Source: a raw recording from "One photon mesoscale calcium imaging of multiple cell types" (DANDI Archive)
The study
One-photon widefield imaging of the dorsal cortex of mice expressing GCaMP6 in one class of neuron (excitatory, or PV, SOM or VIP inhibitory interneurons). Excitatory-line mice were imaged awake and anaesthetized, interneuron lines awake, so that cortex-wide activity can be compared across brain states and cell types.

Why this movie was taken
It is one of many recordings in that collection and was not chosen for what it shows. Awake mouse VIP06, GCaMP6 in VIP interneurons; no stimulus or behaviour is recorded. Both hemispheres are seen from above, front at the top. Left: raw fluorescence at 470 nm excitation, blood vessels dark. Right: 470 nm dF/F minus 395 nm (largely calcium-insensitive) dF/F, each against the pixel's median in this clip, from -2.2% (black) to +6.5% (white), so no change is dark grey; brighter means more calcium. The signal is pooled; single cells are not resolved. Each frame averages 3 raw frames taken at 10 Hz (0.3 s per frame; 200 frames, 0 to 59.7 s), an excerpt of a longer run. Images were shrunk and smoothed; motion and bleaching were not corrected. Vessel-shaped changes and flicker outside the brain are residual blood or movement signals. Scale is not reliably recorded; the picture may be mirrored.

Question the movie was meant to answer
How does pooled VIP interneuron calcium vary over time and across the dorsal cortex in an awake mouse, and how do the two hemispheres compare?

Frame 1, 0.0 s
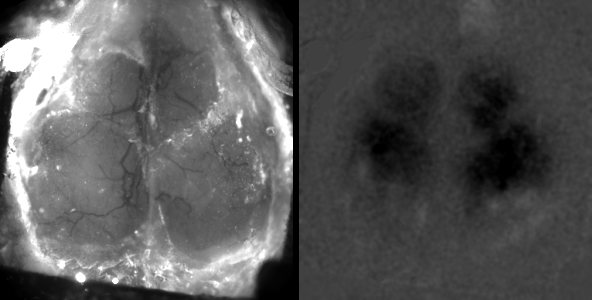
VIP interneurons are a sparse class of GABAergic cells, concentrated in the upper cortical layers. In other work on mouse cortex, they mainly inhibit SOM interneurons, which relieves pyramidal dendrites of inhibition. They are excited by acetylcholine, serotonin and long-range cortical input, so they often become active with arousal, running or whisking. Here GCaMP6 reports calcium entering these cells as they fire, pooled over many somata and processes. The recording asks whether this population rises and falls as one across the dorsal cortex or region by region, and whether the hemispheres match. With no behaviour recorded, the cause of any change must be inferred.

At the start, the VIP population is in a regional lull. Calcium lies below its clip median in frontal, probably motor, cortex and in more lateral cortex behind it, probably somatosensory, on both sides. Midline and posterior cortex, probably including retrosplenial and visual areas, stay near their medians. The roughly mirrored pattern suggests shared drive, through callosal connections or common subcortical input, although the dip is deeper in one hemisphere. The gap between its two low patches follows the bright skull suture, so bone may mask a continuous low zone. Because the median is the reference, "low" means less active than usual here, not silent.

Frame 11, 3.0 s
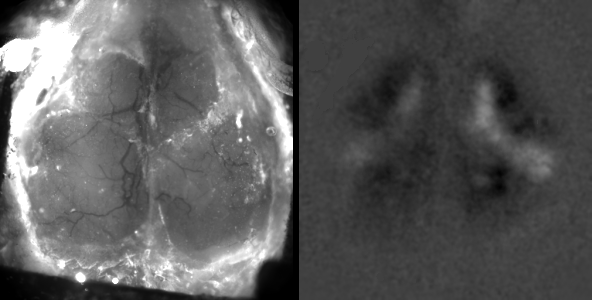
The VIP lull deepens, then breaks in a fast, regional activation. After a brief partial recovery at 0.6 s, calcium falls again across frontal and lateral cortex, bottoming out at about 1.8-2.4 s, most deeply in the hemisphere that was already lower. By 3.0 s, a band from medial frontal cortex back to lateral, probably somatosensory, cortex has risen above its median. Its weaker counterpart in the other hemisphere forms two separate patches. The band's middle swings from about 1% below to 1.4% above its median within 0.3 s, which suggests a synchronous burst of VIP firing, more than a slow blood-volume change.

Cortex beside the band stays low. Posterior cortex also dips during the lull, but only about a third as far as frontal cortex or less, and takes no part in the band, so a uniform arousal signal cannot explain this alone. In other work, motor cortex projections excite VIP cells in whisker somatosensory cortex (PMC9613627), so a movement or whisking bout is possible. The same hemisphere swings further both ways, which could reflect stronger drive, expression or optical access. The band crosses the suture, so bone does not fully mask VIP signal there.

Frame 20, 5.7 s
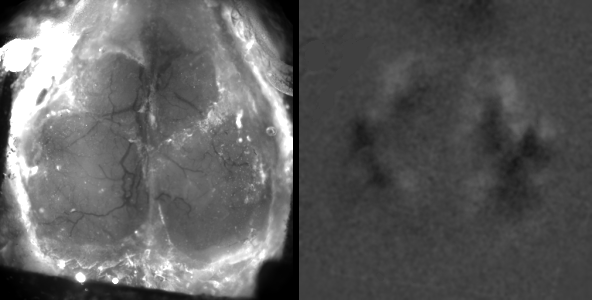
The VIP burst peaks at 3.3 s, when the weaker hemisphere's two patches join into a continuous band, then ends within about a second as the pattern partly reverses. The lateral, probably somatosensory, part of the band fades first, by 3.6 s. Activity persists near the band's middle through 3.9 s and is nearly gone by 4.2 s. Staggered endings suggest that drive is withdrawn area by area, although GCaMP's own decay blurs the timing.

The low zone behind the band then spreads, covering much of parietal and somatosensory cortex on both sides by 4.8 s, while anterolateral, probably motor, cortex goes from low to slightly above its median. By 5.7 s the trough has shrunk to more lateral strips. Falling long-range or cholinergic excitation, or rebounding SOM inhibition of VIP cells, could produce it. A delayed blood-volume rise, imperfectly corrected, could deepen it, but the trough began outside the band, so it is not simply the band's aftermath.

Both hemispheres share the sequence, again more strongly on the same side, favouring shared drive with unequal gain or visibility.

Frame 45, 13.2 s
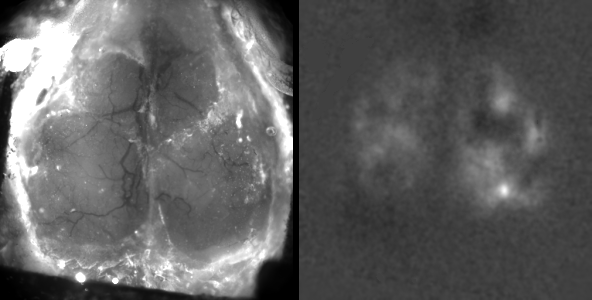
VIP activity moves between cortical regions, and the hemispheres briefly part company. At 8.1 s, medial frontal and posterolateral parietal cortex in the usually weaker hemisphere rise above their medians while central cortex opposite remains deeply low. Unequal gain alone, as I suggested earlier, cannot produce opposite signs, so each side must also receive some drive of its own, perhaps from lateralized movement or touch.

By 9.6 s parietal VIP populations are active on both sides while frontal cortex dips. At 10.8 s the parietal activity is fading as low zones spread through frontal and lateral cortex. An anterolateral strip is active by 12.0 s, mainly in the stronger hemisphere. By 13.2 s VIP calcium is up across much of both hemispheres, around a low central pocket on the stronger side, with the most posterior cortex still near its median.

This broad rise could reflect arousal or movement adding to regional input. Its small, intense parietal focus suggests strong local recruitment, though locally dense expression could exaggerate it.

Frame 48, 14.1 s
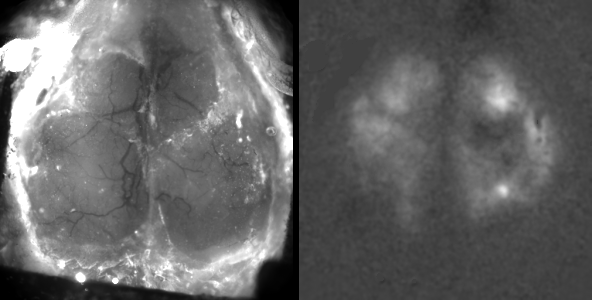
VIP activity shifts its weight from parietal to frontal cortex, on both sides together. Parietal populations strengthen until 13.5 s, then fade. Frontal, probably motor, VIP cells climb from 13.8 s and are brightest at 14.1 s, most strongly in the usual stronger hemisphere. Lateral cortex is also recruited further; the dark specks in the strip on that side stay fixed and follow the same rise only weakly, so they are probably debris or bone diluting the signal, not movement.

The low central pocket persists between the rising frontal zone and the fading parietal one, with no clear counterpart opposite. A wave spreading through neighbouring cortex should have crossed it, so separate inputs arriving at different times, long-range or thalamic, seem likelier. Local SOM inhibition could hold the pocket down. The brain image is not measurably displaced here, so movement artefact does not explain the frontal rise; motor recruitment is possible but nothing recorded shows it.

The small parietal focus dims only modestly as its surroundings fade, so it is partly independent of the broader parietal activation.

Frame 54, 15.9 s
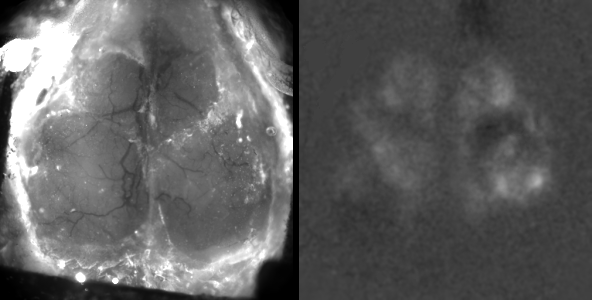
VIP activity swings back from frontal to posterior cortex, reversing the earlier shift. Frontal, probably motor, populations stay active on both sides until about 15.0 s while parietal activity in the weaker hemisphere fades, then decline together through 15.9 s. The lateral strip fades with them. At 15.3 s, posterolateral cortex, probably posterior somatosensory or parietal, switches on within one frame in the stronger hemisphere, and a weaker, broader patch returns opposite. Such an abrupt start suggests synchronous new input, perhaps sensory feedback from a movement, while the slower frontal decline partly reflects GCaMP decay.

A second intense focus appears lateral to the first. The first had dimmed by 15.0 s and rebrightens with its surroundings, so it shares their drive despite its earlier partial independence.

The central pocket widens laterally and deepens, and by 15.9 s a faint low gap separates frontal and parietal activity opposite. Suppression of VIP cells there may therefore be bilateral but unequal, although a delayed blood-volume rise could add to it.

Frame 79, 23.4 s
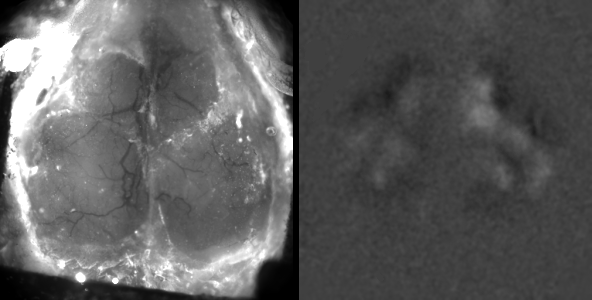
VIP populations cycle through distinct regional patterns, each replaced within roughly a second or so, and then return to one resembling the 3.0 s band. At 18.3 s frontal, probably motor, populations are active as a mirrored pair, with matching low posterolateral zones, so shared bilateral drive dominates. By 21.0 s activity has moved into parietal and somatosensory cortex, and frontal cortex falls low only in the weaker hemisphere, further evidence for side-specific input. Medial cortex is low on both sides at 22.2 s.

By 23.4 s VIP cells at the medial edge of the former central pocket have flipped to active, as part of a band from medial frontal to lateral cortex, while lateral frontal cortex dips bilaterally. The repeat suggests a recurring cortical network, perhaps engaged by repeated movement.

The small parietal focus is obvious at 22.2 s, about 1.2% above its surroundings. At 21.0 s it is still about 0.9% above them, though the broad activation hides it, so locally dense expression remains a plausible reason why it stands out. Most posterior, probably visual, cortex stays near its median, arguing against uniform arousal drive.

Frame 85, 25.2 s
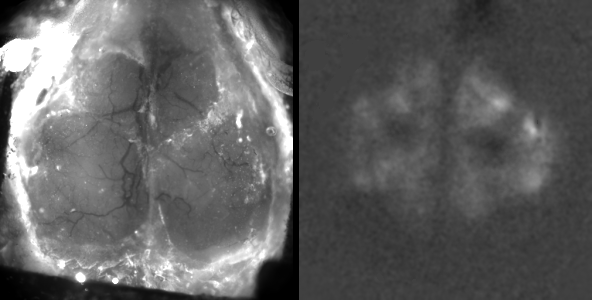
VIP populations recover from a brief lull into a broad bilateral activation, with frontal cortex among the first areas to switch on. The medial frontal-to-lateral band fades by 24.0 s, as parietal and somatosensory cortex fall low on the stronger side. By 24.3 s frontal, probably motor, VIP cells have switched on in both hemispheres within one frame, favouring shared synchronous drive. Lateral cortex starts with them, most clearly in the weaker hemisphere, where posterolateral cortex rises in the same frame. On the stronger side posterolateral cortex strengthens at 24.6 s and parietal cortex rises above its median only by 24.9 s. Frontal therefore leads parietal there, the reverse of 13-14 s, while opposite the two are nearly simultaneous.

At 25.2 s active cortex surrounds a low central pocket in each hemisphere, deeper on the stronger side. This supports bilateral but unequal suppression or missing drive, perhaps in limb somatosensory cortex.

The brain image shows no measurable displacement at this onset, so motor-related drive with later sensory feedback, or arousal, remains a guess. The new lateral focus borders fixed specks that dilute the signal, which would weaken rather than exaggerate it.

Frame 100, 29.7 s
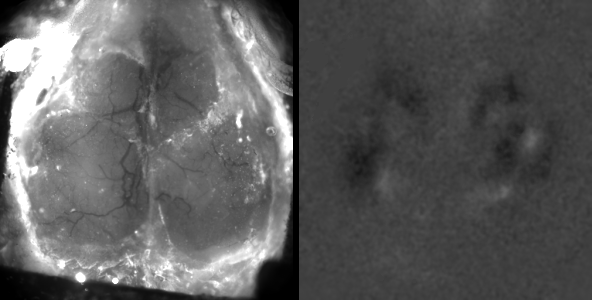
VIP activity becomes nearly continuous across both hemispheres, then gives way to a patchy lull. At 25.8 s frontal VIP cells strengthen while the stronger side's central pocket deepens. By 26.7 s that pocket has filled, as has its weaker counterpart, leaving frontal, somatosensory and parietal populations active together. The pocket's VIP cells can therefore join, so it is not fixed missing signal; late recruitment probably reflects delayed input or release from local inhibition.

The fall is staggered. Posterolateral cortex on the stronger side drops below its median by 27.6 s, while mirrored lateral strips outlast most other activity through 28.8 s. By 29.7 s frontal cortex is low bilaterally and the weaker side's lateral strip has reversed. Falling cholinergic or long-range excitation could explain this, with delayed blood volume contributing.

Small paired parietal patches appear at 29.7 s, suggesting renewed shared input. On the stronger side, lateral cortex is still about 1% above its median at 28.8 s beside fixed specks that barely change, so this late activity belongs to the tissue and not to the specks.

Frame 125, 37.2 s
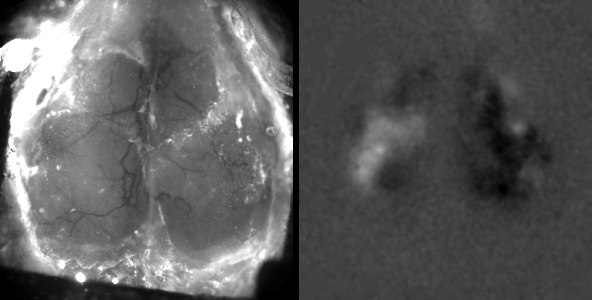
VIP populations in the two hemispheres move from shared activation to opposite states, twice, as they did briefly near 8 s. The paired parietal patches diverge by 30.9 s, when only the weaker side's is brighter. By 32.1 s, frontal and lateral VIP cells are active on both sides, but central-to-parietal cortex is low on the usual stronger side. That side's lateral strip has reversed by 33.6 s while its counterpart persists, so one hemisphere's map is then partly the inverse of the other's (correlation about -0.4).

Coordination partly returns at 34.8-36.0 s: anterolateral strips activate beside low medial frontal cortex on both sides. By 37.2 s, a band spans lateral to medial, probably somatosensory, cortex in the weaker hemisphere, while VIP calcium opposite falls deeply from frontal to parietal cortex. The "stronger" label therefore does not predict which side is more active, so input must be lateralized, perhaps by one-sided touch or movement. Callosally recruited inhibition could deepen the contrast, as could delayed blood volume. An intense focus near the suture brightens at 34.8-36.0 s and survives, dimmed, within the low zone, suggesting partly separate local drive.

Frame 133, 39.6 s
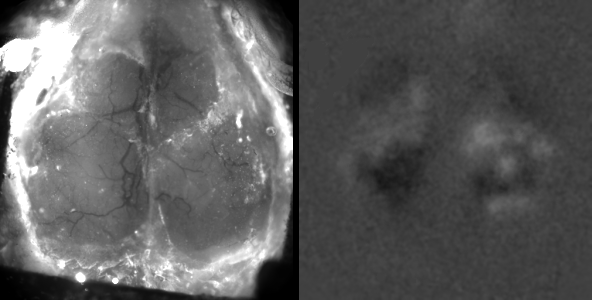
VIP populations swing from opposite hemispheric states back into a mirrored pattern, then diverge more mildly. On the usual stronger side, the focus near the suture brightens at 37.5 s while its surroundings are still low. By 38.1 s somatosensory cortex around it has flipped to active, matching the other side's fading band. Such a fast reversal makes delayed blood volume an unlikely sole cause of the preceding low. Renewed excitation or release from inhibition fits better, and the focus may be where that input arrives first.

Through 38.7 s both hemispheres share active somatosensory cortex between low frontal and parietal zones. The split therefore came from a passing imbalance in input, perhaps when one side's limb or whisker drive preceded the other's.

By 39.3 s the weaker side's parietal trough has spread and its activity has shifted toward medial frontal cortex. At 39.6 s medial, perhaps limb, somatosensory VIP cells strengthen opposite, alongside a small parietal focus. A narrow strip behind the trough, perhaps at the parietal–visual border, is active only on that side, suggesting local or lateralized drive.

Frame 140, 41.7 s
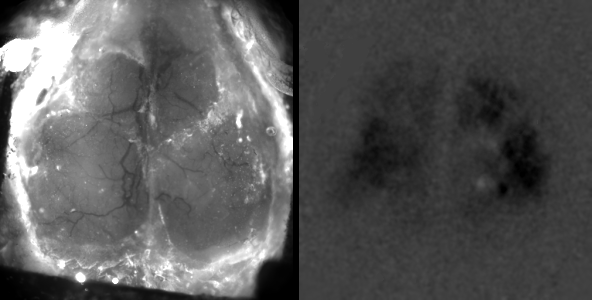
VIP populations briefly re-synchronise across the hemispheres, then sink into a bilateral frontal and lateral lull much like the one that opened the clip. Through 39.9-40.2 s, medial frontal-to-somatosensory VIP cells are active on both sides and the weaker side's parietal trough fills in. A faint posterolateral patch there also shows that the strip I called one-sided has a weak counterpart, so its drive is probably shared but unequal.

Lateral frontal cortex is already low during this activity, and on the stronger side a lateral low zone is growing. By 40.8 s most medial activity has faded, while frontal and lateral lows are distinct on both sides, then spread through 41.7 s. This order suggests drive is withdrawn laterally first, or that SOM inhibition strengthens there; delayed blood volume could deepen the later phase. Posterior cortex stays near its median, so the fall is again regional.

A small parietal focus, medial to the earlier one, peaks at 41.4 s and may be local recruitment. The sharp dark spot beside it is the earlier focus itself, now about 1% lower than its surroundings. The same patch overshoots in bursts and undershoots in lulls, so high local gain, perhaps dense expression, explains it better than movement.

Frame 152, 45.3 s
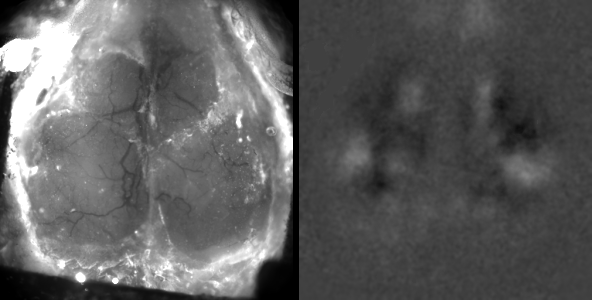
VIP populations swing twice from bilateral lull to patterned activation. The lull is deepest laterally on the stronger side at 42.3 s. By 42.9 s, probable medial somatosensory VIP cells have switched on in both hemispheres, beside low posterolateral cortex. This mirrored burst has largely faded by 43.5 s, and calcium then falls across frontal, somatosensory and parietal cortex to a broad trough at 44.7 s.

By 45.3 s medial frontal and lateral, probably somatosensory, populations are active on both sides, although low zones persist between them. Paired, separated onsets within 0.6 s suggest synchronous long-range or thalamic input to a motor–sensory network, rather than spread through neighbouring cortex. Blood volume rising after the first burst could deepen the trough, but the trough extends beyond the burst and reverses too quickly for that to be its only cause. The brain image is not displaced at this onset, and the diffuse brightening in front of the cortex has come and gone over seconds throughout the clip, so it is probably residual blood signal and says nothing about motor drive.

The medial parietal focus vanishes by 42.3 s while the dark, high-gain spot beside it stays about 1% below its surroundings, so the two neighbours are driven separately.

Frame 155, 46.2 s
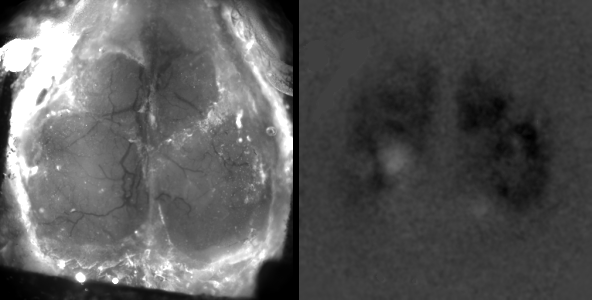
The VIP burst collapses within a second into a bilateral frontal and lateral lull, while one patch in the weaker hemisphere is recruited against the trend. Medial frontal and lateral populations fade on both sides together from 45.6 s, so the shared drive that started them probably ends for both at once. On the stronger side, the lateral patch shrinks to a small core by 45.9 s, then joins a deep frontal-to-lateral low at 46.2 s. Blood volume rising after the burst could deepen this low, since it covers recently active cortex, and fixed specks that dilute the signal there may add to its patchiness.

Meanwhile, probable somatosensory VIP cells just medial to the weaker side's fading lateral patch, faintly active since 45.3 s, brighten sharply at 46.2 s. Their mirror region is low, so this is renewed evidence for lateralized input, perhaps touch or movement of one limb. The brain image is not displaced at that moment, making movement artefact an unlikely explanation for the patch.

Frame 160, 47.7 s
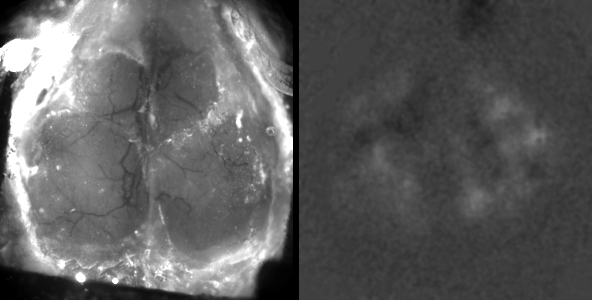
VIP populations climb out of the lull region by region, parietal cortex first and anterolateral cortex later. The frontal and lateral lows are still deep at 46.5 s. Parietal VIP cells then become active on both sides by 46.8-47.1 s, as a compact patch on the stronger side and a more diffuse one opposite. Faint, mirrored anterolateral strips, probably motor or orofacial sensory cortex, follow at 47.4 s. By 47.7 s, lateral cortex on the stronger side has flipped from low to active within 0.6 s, while a low remnant persists in the weaker hemisphere. This resembles the parietal-to-frontal order at 13-14 s and fits staggered, largely shared input better than one global arousal signal.

The weaker side's somatosensory patch fades and extends toward parietal cortex. A smaller patch near its mirror position emerges by 47.4 s, so the input I called lateralized may be partly shared but delayed. The brain image stays still during this recovery, so neither the lateral focus nor its speed is a movement artefact; the darkening in front of the cortex is probably a slow residual blood signal.

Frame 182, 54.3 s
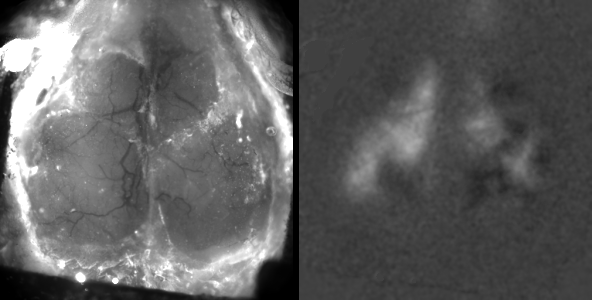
VIP populations run through one frontal–lateral activation dominated by the usually stronger hemisphere, then the weaker hemisphere takes the lead and builds a medial frontal-to-lateral band. By 48.9 s parietal activity has given way to frontal, probably motor, and lateral activity on both sides, surrounding a low central pocket on the stronger side. Frontal cells peak at 49.5 s, almost three times higher on the stronger side. The small parietal focus flares beside the pocket at 49.5-49.8 s with a dimmer mirror-image partner opposite. The focus usually swings about 1.7 times as far as its surroundings, so dense expression probably enlarges it, but here it is almost four times as bright and has a partner, suggesting matched bilateral input as well.

The stronger side's frontal activity has mostly gone by 51.3 s. The weaker side's dips only briefly, is back to its earlier level by 52.2-52.8 s, and extends into a broad, continuous band by 54.3 s, while the counterpart is two patches separated by low cortex. The network resembles that at 3.0 and 23.4 s, so it can probably be recruited with different hemispheric weighting, perhaps by one-sided movement. Low zones behind both bands could reflect SOM inhibition or withdrawn drive. Posterior cortex is near its median at 54.3 s, arguing against uniform arousal.

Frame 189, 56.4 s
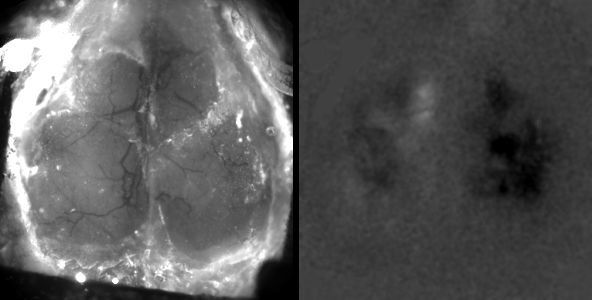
VIP populations briefly balance across the hemispheres, then lose drive from lateral to medial cortex, ending in an unequal lull. The weaker side's lateral, probably somatosensory, activity fades from 54.9 s, while medial frontal cells on the stronger side brighten to nearly match their partners by 55.2 s. The one-sided lead at 54.3 s was therefore partly a delay of under a second, consistent with shared input arriving unevenly or with callosal recruitment.

By 55.8 s the stronger side's frontal activity has nearly gone. Only a medial frontal, perhaps motor, core persists opposite, dimming by 56.4 s, so its drive probably outlasts the rest.

The low zones behind and between active patches on the stronger side deepen from 54.6 s, while neighbouring cells are still active, then merge from frontal to parietal cortex by 56.4 s; a weaker lateral counterpart forms opposite. That early start favours local SOM inhibition or withdrawn excitation, with delayed blood volume perhaps adding later. If these VIP cells are firing less, SOM cells there may be freer to inhibit pyramidal dendrites.

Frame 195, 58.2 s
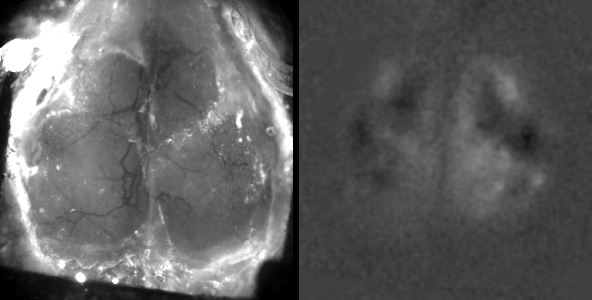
VIP populations re-engage in two steps, anterolateral cortex first and parietal cortex about a second later. As the medial frontal core fades, mirrored anterolateral strips, probably motor or orofacial sensory cortex, activate at 56.7-57.0 s, and the strip on the stronger side is brightest at 57.3-57.6 s. Lateral, probably somatosensory, VIP cells fall further on both sides meanwhile, so shared drive reaches one area while its neighbour loses excitation or is inhibited.

From 57.6 s a medial parietal patch on the stronger side grows laterally, and by 58.2 s parietal cortex there has flipped from deep low to active, with a weak counterpart opposite and a medial frontal strip rising too. This reversal is too fast for blood volume alone. The continuous expansion allows local spread, or graded input.

The small parietal focus, among the darkest points within its surroundings during the lull, is bright again by 58.2 s, so locally high gain, perhaps dense expression, probably exaggerates its swings in both directions.

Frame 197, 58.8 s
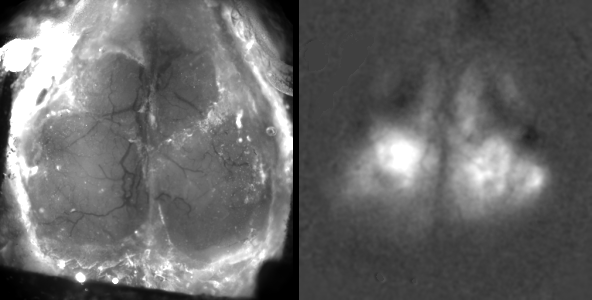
Parietal VIP populations erupt into a strong bilateral burst, with the usually weaker hemisphere starting later and then overtaking. Parietal and posterolateral cortex there, still near or below its median at 58.2 s, is clearly active by 58.5 s. By 58.8 s its core reaches the top of the display range, so its true peak may be higher. The stronger side brightens more evenly, with a separate lateral focus. This short lag fits uneven shared input, perhaps thalamic, or callosal recruitment. The steep rise favours synchronous firing over blood volume, and the brain image is not measurably displaced during it.

Medial frontal strips, probably motor, strengthen on both sides as the anterolateral strips fade, so frontal drive shifts medially. Lateral frontal pockets stay low, and most posterior cortex rises only about 0.5%, some of which may be light scattered from the burst (PMC7647397), so arousal could add to this burst but not shape it alone. In other work running activates VIP cells in visual cortex (PMC5946730), so the weak posterior response also argues against running as a full explanation.

The small parietal focus is still about 1% above its own surroundings at 58.8 s, although the broad burst now hides it.

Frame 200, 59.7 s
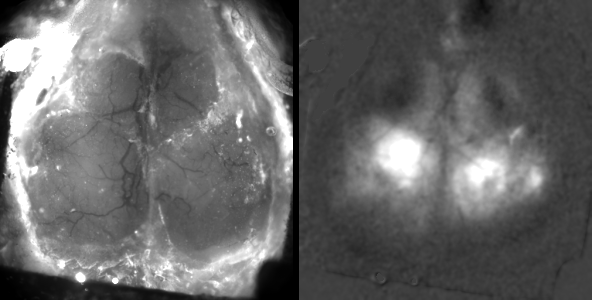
Parietal VIP populations hold their burst while activity, after widening until 59.1 s, narrows onto a core in each hemisphere, so drive becomes more focal rather than spreading across the cortex. The weaker side's core widens quickly by 59.1 s, then contracts slightly by 59.7 s. Opposite, a smaller core keeps strengthening as the surrounding anterior parietal cells and the lateral focus dim. Continued input, perhaps reinforced by recurrent cortical excitation, probably sustains the cores, although GCaMP decay prolongs them and display saturation hides their peaks.

Medial frontal, probably motor, VIP cells fade on both sides from 59.1 s, and lateral frontal pockets remain low, so frontal drive weakens before parietal drive. Edges outside the brain and a suture streak sharpen by 59.7 s, with the only clear displacement of the brain image in the clip, far too small to create the burst. The animal may be moving by then, but this shift begins about a second after the burst starts, so it cannot establish the cause.

The clip ends with VIP activity regional, largely paired across hemispheres, but with a changing balance: the usually "weaker" side now has the larger response, so that label is not a fixed gain.

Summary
VIP interneurons are sparse inhibitory cells. In other cortical work they are excited by long-range and cholinergic input and inhibit SOM cells, which frees pyramidal dendrites. Here their pooled GCaMP6 calcium moved as a shifting regional mosaic on top of a shared rise and fall. Frontal and lateral populations began in a bilateral lull (0.0 s), and a medial frontal-to-lateral band then switched on (3.0 s, peak 3.3 s). Activity later moved from parietal to frontal cortex (13-14 s) and back to posterolateral cortex (15.3-15.9 s). Broad recruitment at 25-27 s filled the low central pockets before another lull. The hemispheres took partly opposite states near 8, 33.6 and 37.2 s, and realigned by 38.1 s. Lulls and mirrored bursts alternated from 41 to 47 s, and the frontal-to-lateral band recurred at 54.3 s. The largest response, a bilateral parietal or neighbouring somatosensory burst, began around 58.2-58.5 s and was still strong at 59.7 s. Shared long-range or thalamic drive, adjusted locally and by hemisphere, probably explains this pattern, but neither inputs nor behaviour were recorded.

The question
The movie answers this partly. Pooled VIP calcium changes within 0.3-1 s and differs sharply between regions: frontal, somatosensory and parietal areas fluctuate most. Posterior, probably visual, cortex varies about 40% as much as the cortical average and tends to follow it, some of it possibly scattered light. One pattern with the same sign almost everywhere carries about 55% of the variance, so brain-wide drive such as arousal is not excluded; it is just not enough. Mirrored points usually rise and fall together (median correlation about 0.7, near zero when one side is shifted in time), but differ in size and timing and sometimes in sign (8.1, 33.6, 37.2 s; locally at 39.6 s). One side swings further in about 83% of frames, yet the other leads at 54.3 s and has the larger core at 59.7 s. This is one mouse for one minute. Area names are approximate, and residual blood signal, unequal optical access or expression and display saturation limit amplitude comparisons. Brain displacement was negligible until the last 0.3-0.6 s. Causes remain unanswered.

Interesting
1. Central pockets stay low while neighbouring cortex is active (14.1-15.9, 25.2 s), then fill by 26.7 s. SOM inhibition could hold VIP cells down, or input could arrive late. The pattern is fairly certain, the mechanism is not. Image SOM and VIP cells together, and silence SOM cells.

2. The hemispheres alternate between mirrored and opposite states (7.5-8.1, 33.6, 37.2-38.1 s), and the dominant side changes. Lateralized touch or movement, or unequal callosal recruitment, could cause this. I am confident of the switching, not its source. Track both sides' paws and whiskers, and silence callosal input.

3. One small parietal focus overshoots in bursts (13.2, 49.8 s) and undershoots in lulls (37.2, 41.7 s), swinging about 1.7 times as far as its surroundings, so dense local expression or high gain is likely. At 49.8 s it flared well beyond that, with a dimmer mirror partner, so local input probably adds. Confidence is moderate. Use two-photon imaging and map expression histologically.

